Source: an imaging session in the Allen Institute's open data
# A chorus of somatostatin cells swells as a film repeats, and falls quiet when it ends

A mouse ran almost without pause for 76 minutes while films played in front of it. Midway through, one 81-second film was shown 20 times in a row. In its primary visual cortex, a group making up about a third of the somatostatin interneurons doubled its combined activity within six showings. When new films returned, those cells went almost quiet for two minutes and stayed subdued to the end. Other somatostatin cells, scattered among them, followed the film well but as a group changed little with its repetition.

Which cells would grow could partly be told in advance: they tended to be the ones already firing together. The change was also more than a rise in excitability, because the same cells gained responses to some scenes while losing their response to others. All of this comes from one session in one mouse.

## The circuit and the experiment

Somatostatin (Sst) cells are one of the main classes of inhibitory neuron in cortex. Many send their axons to the dendrites of pyramidal cells, where they can limit what incoming signals achieve. Local pyramidal cells excite them through synapses that strengthen during a spike train (Grier et al., 2023, Nature Communications), so sustained local activity recruits them well. They and a second class of interneuron, the VIP cells, inhibit each other, with Sst cells favouring strong stimuli and VIP cells weak ones (Millman et al., 2020, eLife).

Experience shifts this circuit. Over days of viewing one grating, layer 4 Sst cells become more active, and a new grating drives them much less (Hayden et al., 2021, Journal of Neuroscience). VIP cells do the opposite, responding to novel images and being suppressed by familiar ones (Garrett et al., 2020, eLife). This session shows a similar shift in Sst cells unfolding over minutes.

The mouse was a five-month-old male whose Sst cells made the calcium indicator GCaMP6f. It was head-fixed on a running disc and had no task. It saw 26 minutes of films shown once, then the repeated film for 27 minutes, then 24 more minutes of films shown once. "New" and "familiar" here refer to this session, since its earlier viewing history is unknown. The pictures themselves were unavailable, so scenes can be named only by their time in the film.

Eight planes, 66 to 298 µm deep and 400 µm across, were imaged about 11 times a second. They held 134 distinct cell bodies that stayed visible throughout, although drifting focus changed a typical cell's resting brightness about twofold. Signals are given as ΔF/F, the rise in fluorescence as a fraction of a cell's resting level at the time. "Activity" is the time average of a cell's clear calcium transients. Stimulus times agreed with a light sensor on the screen, typically to within a millisecond.

## 1. Sst cells divide into a chorus and soloists

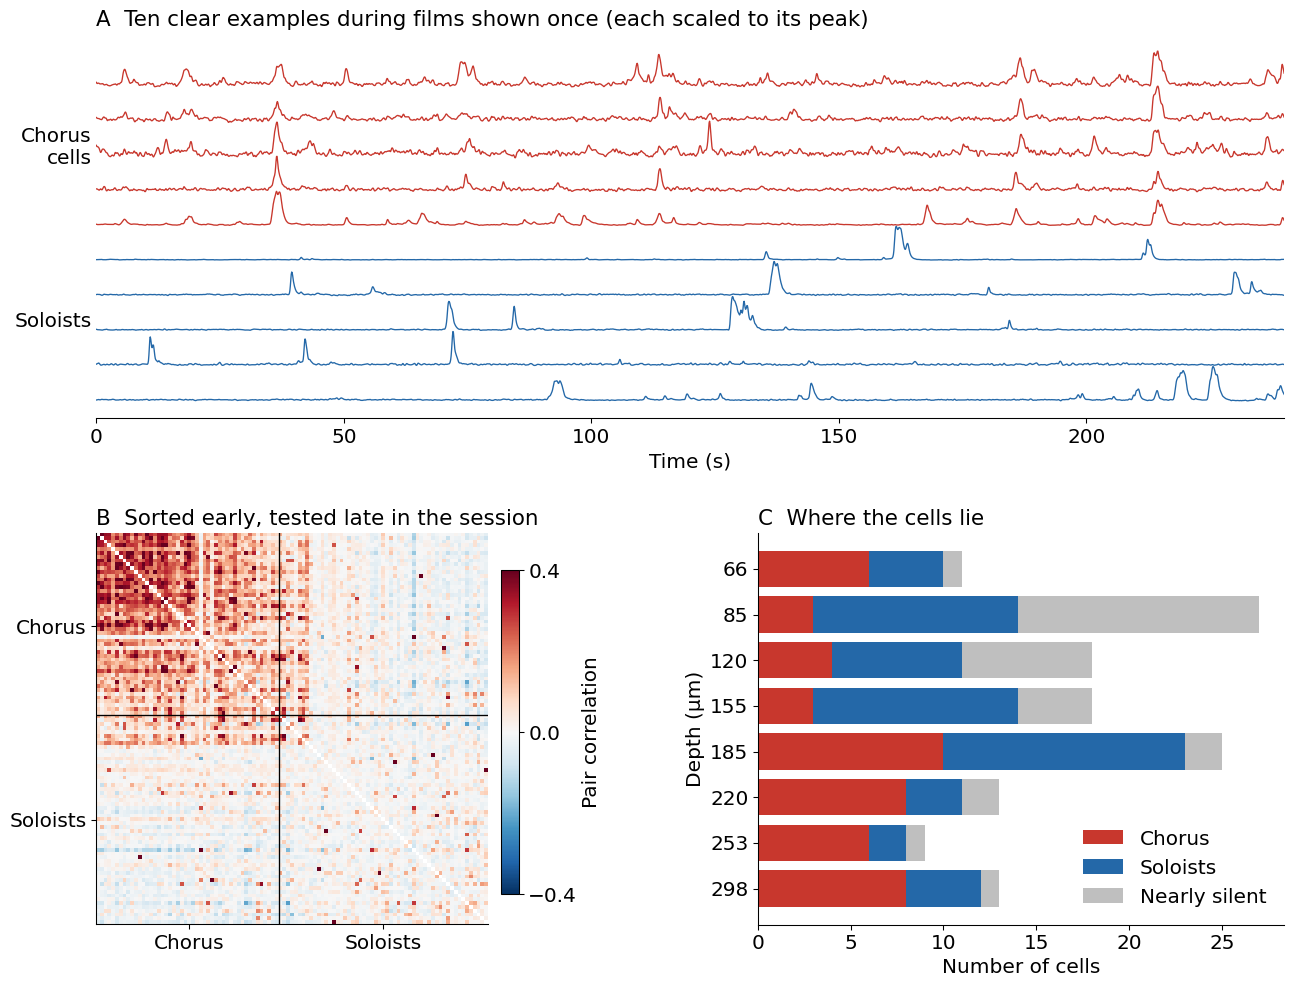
During the opening 26 minutes, 48 cells (36%) rose and fell with the rest of the population, at a correlation above 0.25. I call them the chorus. They fired in shared bursts lasting about a second, some four times a minute, with roughly a third of the members joining a typical burst. Another 55 cells (41%), the soloists, were active but largely independent. The remaining 31 (23%) were nearly silent, showing transients less than 0.5% of the time.

Two chorus cells had a median correlation of 0.22. For two soloists, or a soloist and a chorus cell, it was zero. Each cell kept its place: coupling to the population in the first and last parts of the session correlated at 0.92 across active cells. The border is not sharp, and nine soloists lean towards the chorus, as panel B shows. Chorus cells more than 300 µm apart sideways still correlated at 0.16. So did cells in separate planes, at 0.17, with all the glow of surrounding fibres subtracted.

Soloists fired rarely and hard. They were active 2.7% of the time, against 8.4% for chorus cells, but their largest transients were bigger (median 7.3 against 4.2 ΔF/F). Both groups were visual. A chorus cell's response correlated from one showing to another at a median of 0.72 and a soloist's at 0.52, against about 0.03 at best with timing scrambled. The chorus alone identified the current second of a held-out showing 86% of the time and the soloists 77%, where chance is about 1%.

A split into correlated and uncorrelated Sst cells is known from spontaneous activity in this area (Knoblich et al., 2019, Nature Communications). One plausible explanation is that chorus cells draw on a common pool of excitatory neurons, while each soloist depends on a narrower set. This mouse line also labels some fast-spiking cells, but at 10% or less in most layers (Hu et al., 2013, Frontiers in Neural Circuits), too few to account for the soloists.

## 2. Repetition doubles the chorus within minutes

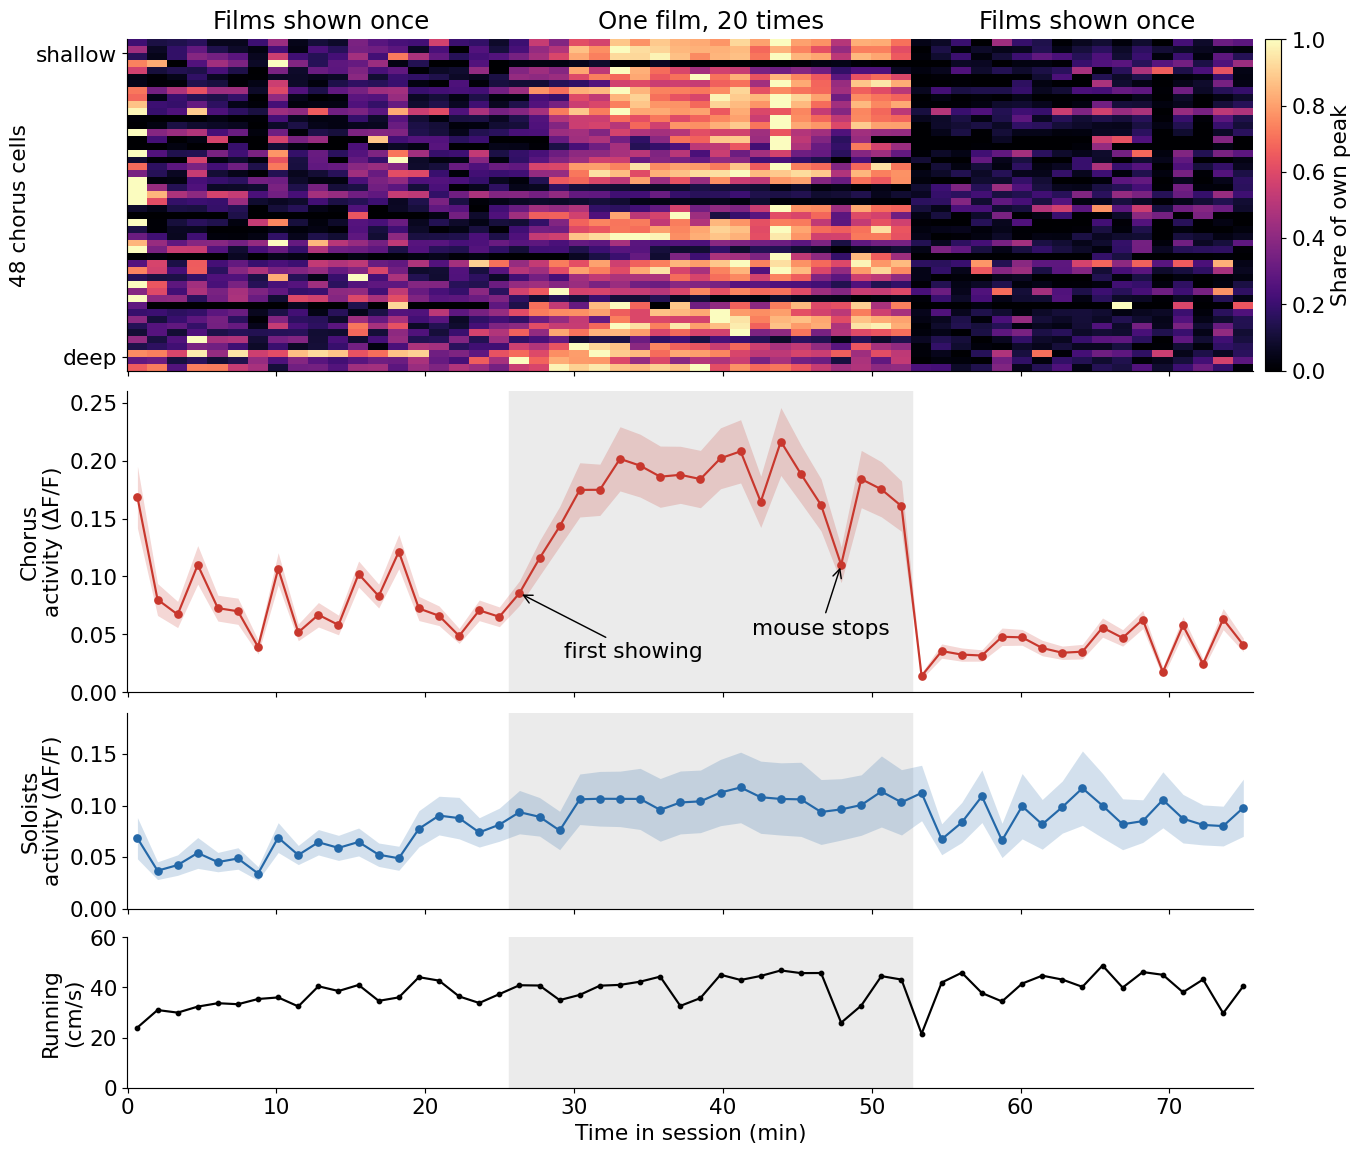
On its first showing, the repeated film was unremarkable. It drove chorus activity of 0.086, close to the 0.075 of the films before it. The second showing gave 0.116, the third 0.143 and the fourth 0.175. Showings 6 to 15 averaged 0.194, a 2.3-fold rise (95% interval across cells, 1.8 to 2.8). The climb had a time constant of 1.7 showings, or a little over two minutes. Activity rose in 41 of the 48 cells and at least doubled in 24. Bursts came nearly eight times a minute and drew in 45% of the chorus.

Soloists changed by a factor of 1.1 (0.8 to 1.4), with 27 of 55 going up. Even the 23 most active soloists had a median ratio of 1.0. Their group's mean had crept up earlier, during the opening films, mostly through a handful of cells. Across all active cells, coupling measured before the film began predicted later growth (rank correlation 0.49). The groups were therefore not picked for the effect they show.

Time alone does not explain the rise, since the chorus had been level for the previous 24 minutes. Mean running speed was 41 cm/s on the first showing and 42 cm/s at the plateau. The focus drifted, but cells that were brightening grew 2.1-fold and cells that were dimming grew 2.4-fold. The surrounding fibres rose only 1.25-fold. Other ways of measuring the cells' signals gave rises of 1.6- to 2.4-fold, so "about double" is the safe summary.

A few viewings thus seem to leave a trace that lasts at least the 81 seconds until a scene returns. That is far longer than ordinary short-term synaptic facilitation. Three mechanisms are plausible, and none was measured. Synapses from the pyramidal cells that a scene activates may strengthen onto chorus cells. VIP cells may lose their response to the scene and release the chorus from inhibition. Or repetition may shift arousal in a way that running speed does not reveal.

## 3. The chorus is commoner at depth but grows least in the deepest planes

Chorus cells made up 22 of the 35 cells below 200 µm (63%), but only 26 of the 99 above (26%). Soloists and nearly silent cells dominated between 85 and 185 µm. The shallowest plane was an exception, with six chorus cells among eleven. The difference comes mostly from finding fewer of the other cells at depth, where rarely active cells may be easier to miss.

Growth was weakest in the two deepest planes. The 34 chorus cells between 66 and 220 µm rose 2.9-fold (2.3 to 3.7), and each of those six planes showed a rise of about twofold or more. The 14 at 253 and 298 µm rose only 1.25-fold (0.95 to 1.75), or up to about 1.7-fold by other measures. These deeper cells started higher, at 0.109 against 0.076, and reached their modest plateau by the third showing.

The deep planes probably lie near the border of layer 4. One reading is that Sst cells there follow the incoming visual signal, while those above depend more on modifiable connections within layer 2/3. This is tentative. It rests on two planes and a dividing line chosen after seeing the data, and growth showed no reliable gradient with depth from cell to cell. The deep cells also still lost about three quarters of their activity when new films returned.

## 4. The same cells gain some scenes and lose others

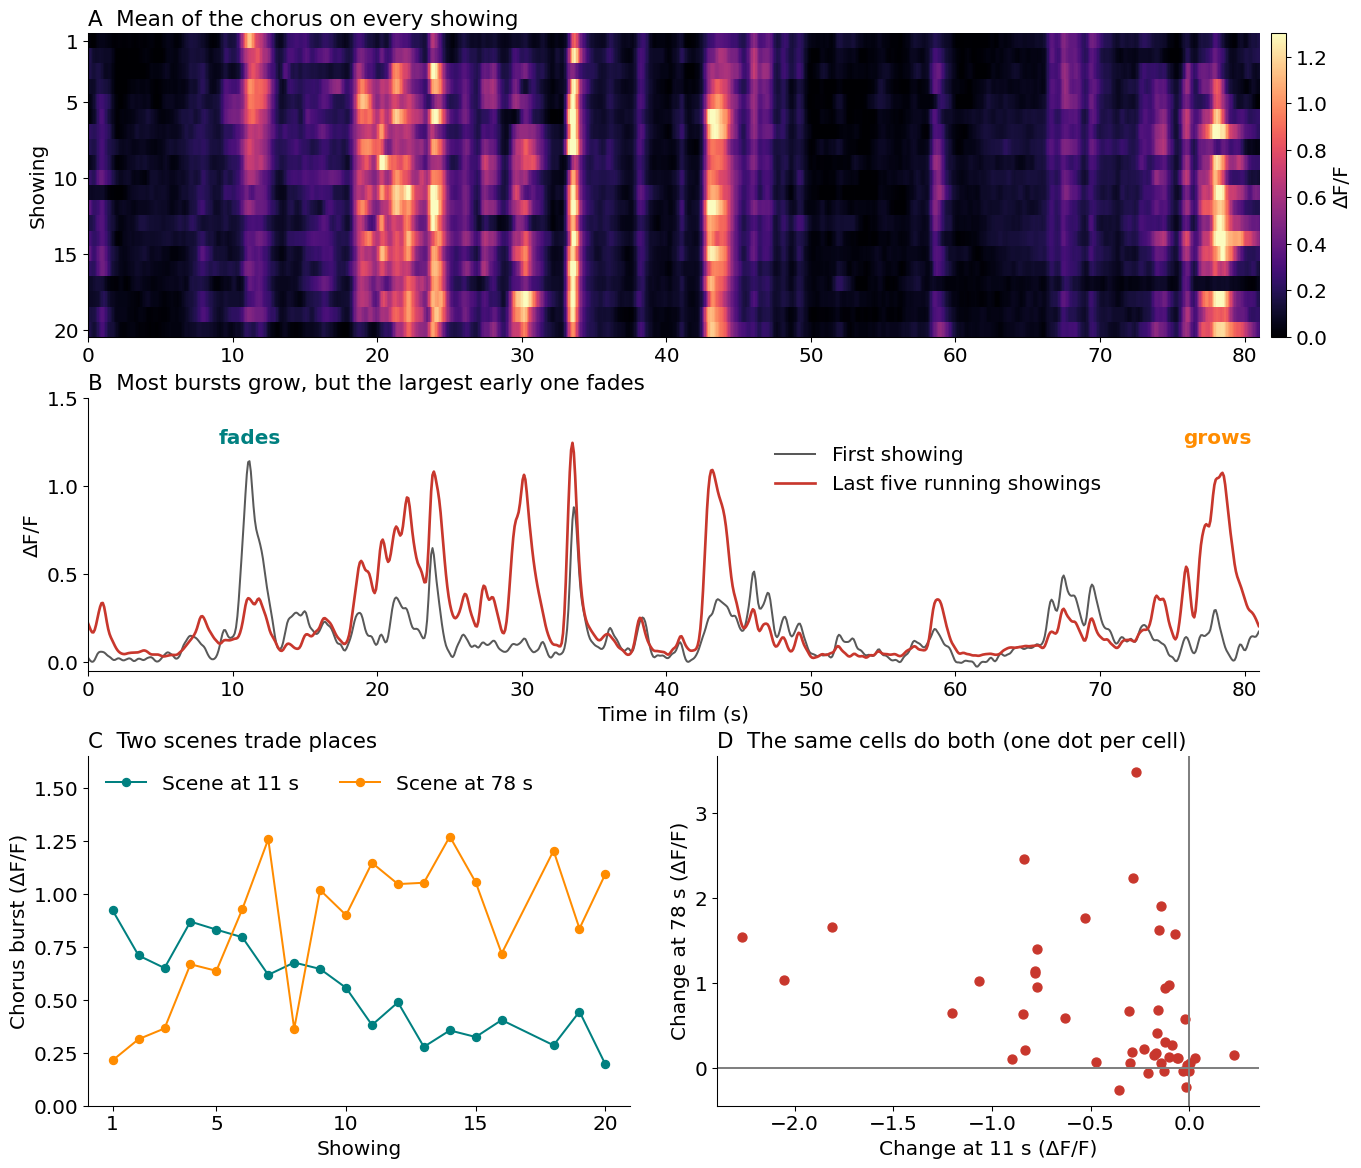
The chorus marked twelve main moments in the repeated film, and half its activity fell within 14% of the film's length. Repetition did not scale these moments alike. Between the first showing and the last five with steady running (the mouse stopped in showing 17), nine bursts grew, by factors of 1.6 to about 8, and three shrank.

The burst at 78 seconds went from 0.22 to 1.00 ΔF/F, and the number of cells responding strongly went from 7 to 26. A burst at 30 seconds was barely present at first and became one of the largest. Meanwhile the biggest burst of the first showing, at 11 seconds, fell from 0.94 to 0.33, and its strong responders from 26 to 10. Smaller bursts at 46 and 67 seconds also declined, though their loss was less consistent in size across ways of measuring.

These opposite changes happened within single cells. Of the 48 chorus cells, 39 both weakened at 11 seconds and strengthened at 78 seconds, some only slightly, and none did the reverse. Random halves of the chorus agreed on how the twelve bursts changed (correlation 0.95). The two processes also tended to keep different time. Most of the overall growth was over by the sixth showing, although the burst at 30 seconds kept growing. The fading continued into the second half of the series (rank correlation with showing number, −0.89).

A change in focus or in general excitability would push all of a cell's responses the same way. Here the change depends on the scene, which points to the inputs that each scene engages. My guess is that a fast gain in recruitment competes with slower adaptation of the excitatory cells that supply the drive, and that the balance differs between scenes. A gradual shift in gaze or pupil size could also favour some scenes over others, and no eye measurements were available to exclude it.

The growing bursts did not move consistently earlier. The six largest shifted by between 0.24 seconds earlier and 0.49 seconds later. The chorus therefore gave no clear sign of anticipating the film.

## 5. When new films return, the chorus falls below its starting level

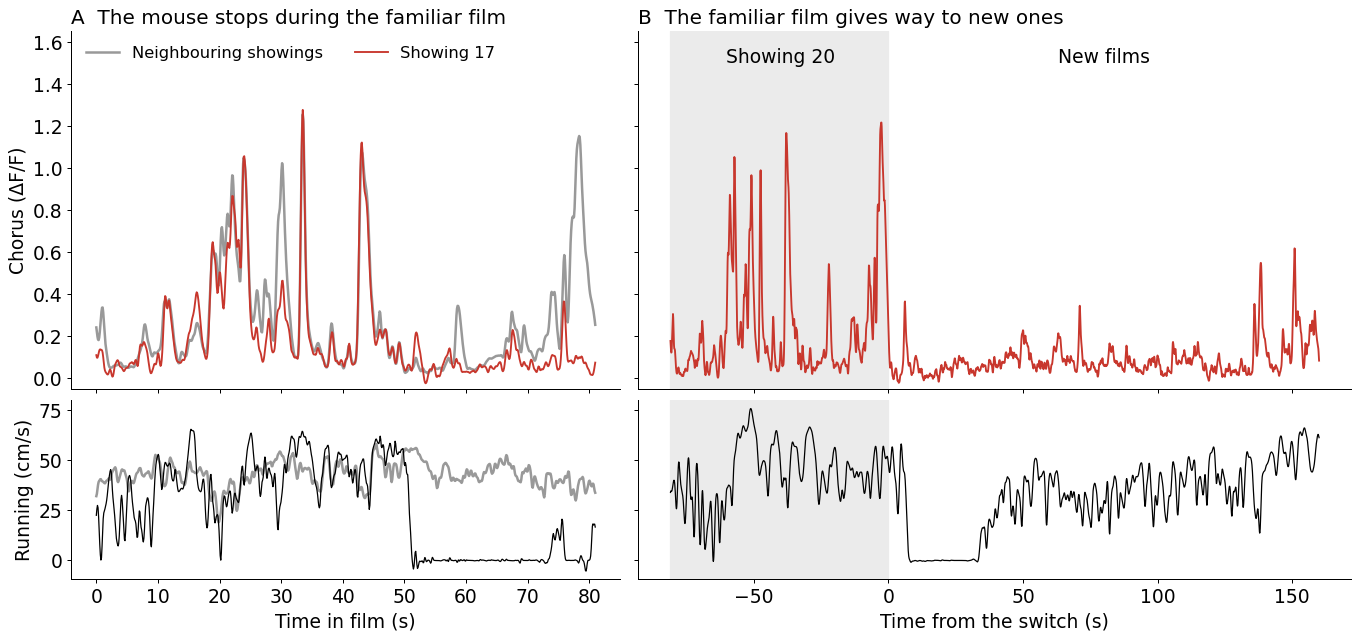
When the twentieth showing ended (panel B), chorus activity fell from 0.161 to 0.014 over the next 81 seconds. This was the lowest such stretch of the session, though one near the 70th minute came close without any switch. Small bursts came at 6 and 71 seconds, and the first large one not until 138 seconds. The soloists carried on at 0.112, against 0.107 during the repeats, so the cortex was still responding and the recording was intact.

The mouse halted seven seconds after the switch and stood for 26 seconds. It made only two long stops all session, so it may have noticed the change, though one event cannot prove that. Standing still does not explain the quiet. Over the following minute and a half it ran at 35 cm/s, and chorus activity remained at 0.014.

Recovery was incomplete. The last 24 minutes averaged 0.040, about a fifth of the plateau and roughly half the level during the opening films. Bursts came 1.9 times a minute, down from 4.1. Of the 48 cells, 42 ended below their opening level, brightening and dimming cells alike. The shortfall remained when the chorus was defined from the late films instead.

So the gain earned by the familiar film did not transfer to other films. A surge of VIP activity at the return of novelty would explain the sudden fall. The lasting shortfall might mean that the circuit had become selective for the repeated film at the expense of others. But the early and late films differed in content, and slow fatigue over the hour is also possible. The familiar film was never shown again, so whether its trace survived is unknown.

One observation argues against a simple rule that novelty silences Sst cells. The very first film of the session drove the chorus hard, beginning about 0.2 seconds after onset. Activity averaged 0.50 over the first ten seconds and 0.14 over the next minute, before settling at 0.075. The mouse broke off its run as that film began, so this may reflect a startle as well as the sudden onset of visual input.

## 6. The film, more than running, times the bursts

This mouse ran 97% of the time, at a median of 39 cm/s, and covered about 1.8 km. While it ran, speed mattered little. It predicted none of the chorus's moment-to-moment variation during films shown once. From the sixth showing of the familiar film, the average of other showings predicted 82% of the variation, and departures from that average followed speed only weakly (correlation 0.14).

The main result survives at matched speed. At 30 to 40 cm/s, chorus activity was 0.075 in the opening films, 0.072 on the first showing, 0.232 at the plateau and 0.041 afterwards. Above 50 cm/s there was no growth (0.133, then 0.116), but fast running fell on particular scenes, which drove the chorus just as weakly at lower speeds. With both scene and speed matched, the rise was twofold. Speed itself partly followed the film. About 19 seconds in, for example, the mouse slowed on 19 of the 20 showings, from an average of 46 to 27 cm/s.

The chorus did not herald such slowing in general. Across 156 bursts in films shown once, speed in the following second did not change reliably.

Stopping could matter more. In showing 17 the mouse stood for most of the last half minute (panel A of the last figure). Chorus activity was 84% lower than for the same scenes in neighbouring showings, mostly because the large burst at 78 seconds vanished. Soloists lost only 20 to 30%. On the next showing the burst was back at full size, so its growth had survived the pause. A brief halt in showing 8 also coincided with that burst shrinking to about a third.

These episodes fit the finding that locomotion raises Sst activity during visual stimulation (Pakan et al., 2016, eLife). Yet the chorus could fire hard without it. During the strong response in the session's first ten seconds the mouse averaged under 5 cm/s, and a burst of 1.2 ΔF/F came while it stood. My guess is that the bursts depend on arousal, which usually accompanies running.

## 7. The tissue itself seems to move with the film

Even cells that hardly fired brightened and dimmed slowly with the film, by around 5%. The pattern repeated from showing to showing (correlation 0.70) and was unrelated to running speed (−0.02). Its sign points to a cause. Cells that were gradually drifting into focus brightened at the moments when cells drifting out of focus dimmed, and a quiet cell's rate of drift predicted its share of the signal (correlation 0.81).

This is what a small vertical movement of the tissue would produce. My guess is that visually evoked changes in blood vessel diameter shift the cortex slightly. The signal was removed as far as possible from the numbers above, though some may remain and flatter the reliability of weakly active cells. The doubling, the scene-by-scene changes and the collapse were all present with or without its removal.

## What this suggests about the circuit

In this mouse, Sst cells carried two kinds of signal. Soloists reported particular moments of a film, with no net effect of repetition. The chorus produced shared bursts whose size depended on the scene, on how often it had just been seen and perhaps on the animal's state.

If those bursts inhibit pyramidal dendrites, as Sst anatomy suggests, then a few viewings are enough to place extra inhibition on most of the scenes that drive the chorus. The return of new films would lift it, leaving dendrites more open to input just when there is something new to learn. That last step is an inference, because no pyramidal or VIP cells were recorded. Alternating familiar and new films while tracking the pupil would show whether the chorus holds a memory of the scenes or reflects the state that repetition induces.

